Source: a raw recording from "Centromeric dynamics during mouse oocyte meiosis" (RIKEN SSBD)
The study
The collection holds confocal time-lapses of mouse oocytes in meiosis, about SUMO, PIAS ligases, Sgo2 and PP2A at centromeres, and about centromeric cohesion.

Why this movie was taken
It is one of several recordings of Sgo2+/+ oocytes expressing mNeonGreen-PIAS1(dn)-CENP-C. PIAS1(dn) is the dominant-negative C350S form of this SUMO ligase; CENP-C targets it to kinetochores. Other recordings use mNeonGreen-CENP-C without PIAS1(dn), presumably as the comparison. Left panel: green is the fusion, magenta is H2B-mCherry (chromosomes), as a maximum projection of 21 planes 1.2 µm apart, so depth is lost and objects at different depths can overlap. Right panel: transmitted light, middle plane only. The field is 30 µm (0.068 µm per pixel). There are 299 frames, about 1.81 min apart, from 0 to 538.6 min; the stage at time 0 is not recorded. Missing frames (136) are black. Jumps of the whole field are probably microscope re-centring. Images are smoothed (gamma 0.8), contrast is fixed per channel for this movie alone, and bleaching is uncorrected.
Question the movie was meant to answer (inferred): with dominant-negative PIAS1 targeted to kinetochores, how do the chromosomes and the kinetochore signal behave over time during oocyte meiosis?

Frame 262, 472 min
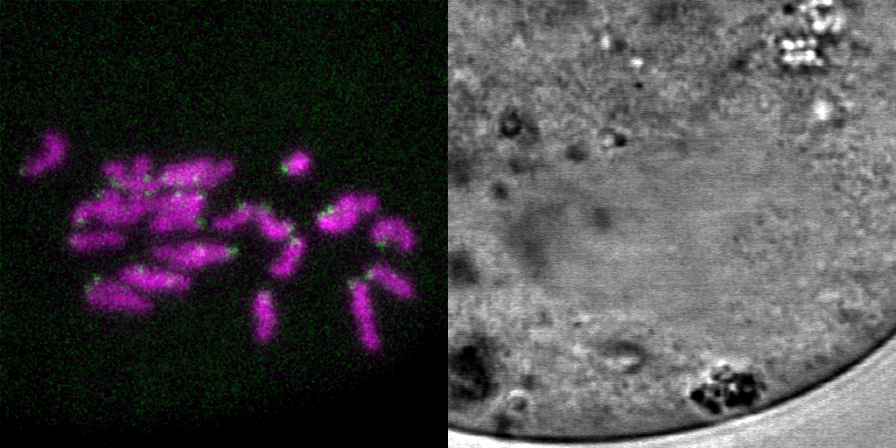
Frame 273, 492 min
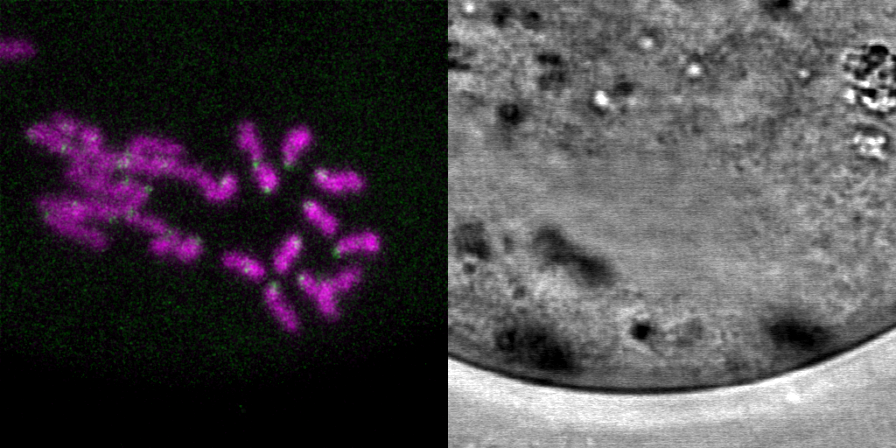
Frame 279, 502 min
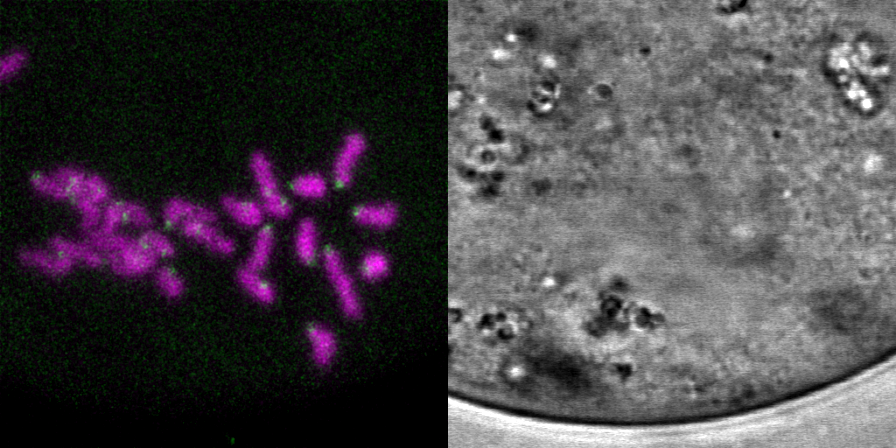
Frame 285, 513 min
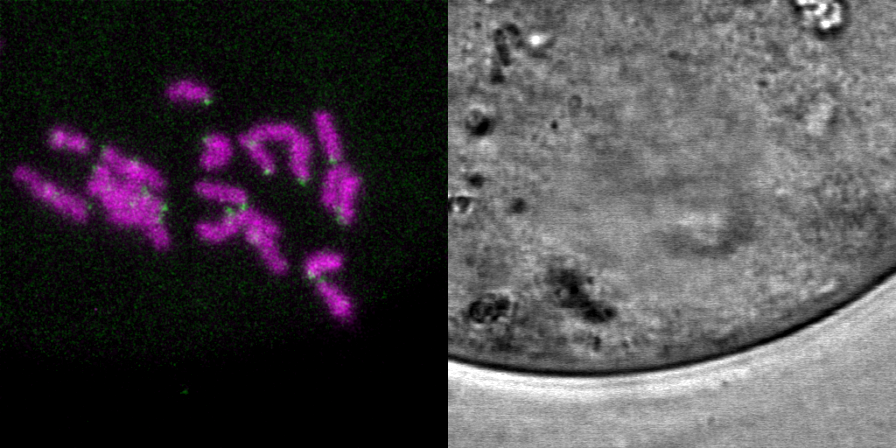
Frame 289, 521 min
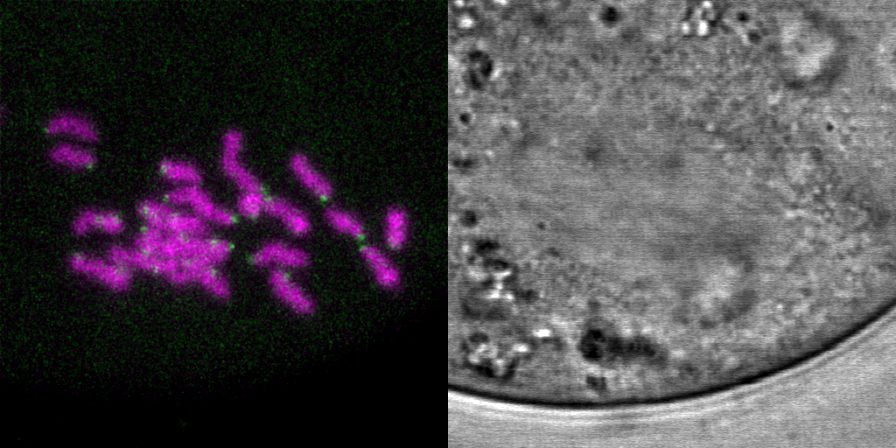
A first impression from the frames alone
Horseshoe bodies with kinetochores at the free ends: chromatids possibly joined at distal arms rather than centromeres. At 513 min one smoothly curved body carries a fusion spot at each free end, about 2.5 µm apart, with no gap in H2B at the bend. A similar C-shaped outline, with fusion signal near its free ends, appears in the pole group at about 430 min. Mouse chromosomes are telocentric, so a normal meiosis II dyad should be joined at the kinetochore end with arms splayed. These bodies look like the reverse. If real, centromeres have parted while distal arms stay attached, through residual arm cohesin, DNA catenation or a telomeric link. Long far-side bodies that look like end-to-end chains at 314 and 539 min could be related. Two unrelated chromatids with overlapping tips remain the simplest alternative, and the horseshoe is not recognisable by 521 min.

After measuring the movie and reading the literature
Horseshoe chromosomes are probably loose chromatids touching
Horseshoe shapes that look like chromosome copies joined at the wrong end are best explained as single chromatids that briefly touch or overlap in a flattened image; wherever neighbouring frames let us follow them, they came apart within minutes.

What could not be tested comes first. There are no z-stacks, no chromosome labels, and no frames from 281 to 284 or 286 to 288, so the best horseshoe, at 513 min, cannot be tracked. Projection of 1.2 µm planes can by itself make two chromatids at different depths look joined.

Mouse chromosomes carry the kinetochore at one end, so a normal meiosis II dyad is a V with both kinetochores at the vertex. The first reader saw the reverse and suggested a distal-arm bond. The outlines exist, but the 513 min body has three fusion spots and 3.1 times the area of a median single chromatid. The two spots called free ends lie on its outer limbs; its arch is probably two chromatids in distal contact with a third abutting. Its H2B is continuous. The 430 min "C" (frame 239) is three or more bodies. A two-chromatid C does form at 240, but at 241 H2B at the bend falls to about a third of the body's median, and by 243 it is gone.

Four distal contacts could be followed, two here and two in the sister recording L4, and all four came apart within minutes. In L4 two rods form a C at 176, separate at 177, touch, form a ring at 180, and are separate from 182 to 184. In another L4 pair a distal tip meets its neighbour's kinetochore end at 266-268, lies further along it at 269-270, and is free at 271. Distal-distal bodies number 7 of 49 and 15 of 86, no more than the quarter expected by chance.

Some results go the other way. Hand-followed vertex pairs lasted about 13-14 min, but automatic frame-to-frame persistence does not distinguish the classes. One pair, frames 236-247, opens at its kinetochores, passes through an inverted U and becomes two rods; L4 264-271 may be similar. That order suits a dyad coming apart, perhaps with a brief distal tie, though sister identity is not shown and an H2B-poor thread is not excluded.

The background fact is that most one-spot bodies carry a terminal spot, so loose single chromatids are common in these two PIAS1(dn) oocytes. That fits the reported need for SUMO and PIAS to maintain pericentromeric cohesion after anaphase I, known here only through PMC12436617's citation of Ding 2018. The cause is not tested here, because the controls opened offer few isolated chromatids. Stable distal cohesion is known in Peromyscus oocytes (PMC11291024); nothing here establishes it in lab mouse.

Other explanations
(a) Sister chromatids with parted centromeres tied at distal arms by residual arm cohesin or catenation (about 6%). For: the 285 arch, repeated contact in L4 176-180, and the kinetochores-first order in one or two events. Against: 4 of 4 followable contacts came apart, one slid, and there is no excess over chance. An H2B-negative thread is not excluded.
(b) A kinetochore-joined dyad coming apart, seen as an inverted U in passing (main 241-247, about 60% for that case; perhaps L4 264-271). Sister identity is inferred. It does not explain 285 or 239.
(c) One long bent chromosome with two kinetochores, a telomere fusion (under 2%). Against: the followable bodies resolve into single-spot rods; 285 totals three chromatid areas.
(d) End-to-end far-side bodies near 314 and 539 min as related links. At frame 175 spots lie inside the chain, and frames 292-299 show changing contacts, which fits abutment better.
(e) Decoding or splice artefact: unlikely, since the shapes appear in clean frames of two movies.

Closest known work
PMC11291024 (opened, passages read), the nearest: Peromyscus oocyte meiosis II, where sisters are held at a distal telomeric satellite block while the kinetochore-bearing block is often separated. Same: distal join with kinetochores parted. Differs: there it is a regular feature of chromosomes with a second satellite block enriched for cohesin protectors; here contacts are brief, in lab mouse, with no such locus shown. What is left as new: nothing established.
PMC12436617 (opened, passages): scores single chromatids and dyads in mouse oocytes and cites Ding 2018 for SUMO/PIAS. Same: precocious single chromatids. Differs: separase regulation; no distal links in the passages read.
PMC8629431 (opened, passages): loss of protection after meiosis I through centromeric REC8 cleavage. Background only.
PMC5454377 (abstract only): premature sister separation in aged mouse meiosis II. Same state, different cause.

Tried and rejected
Reading 285 as one two-kinetochore body: rejected, three spots and about three chromatid areas. Reading 239 as one C: rejected. Tracking 285: not possible, 281-284 and 286-288 are missing. Automatic classification of two-spot bodies is only a rough chance test: it skips 285 (three spots), misses crowded C's such as 240-241, and counts some single rods with a split spot (204, 205) as distal-distal, but it finds L4 176 and 180. Automatic persistence was inconclusive: same class in the next frame for distal-distal 2 of 20, kinetochore-kinetochore 6 of 29, mixed 13 of 57, both movies pooled. The chance test assumes independent bodies, but some recur in successive frames. A maximum projection hides z gaps, so lack of an H2B dip cannot show a join. Controls are weak: L2 ends in anaphase I, and L8 has few isolated chromatids (52 one-spot bodies in 43 frames).

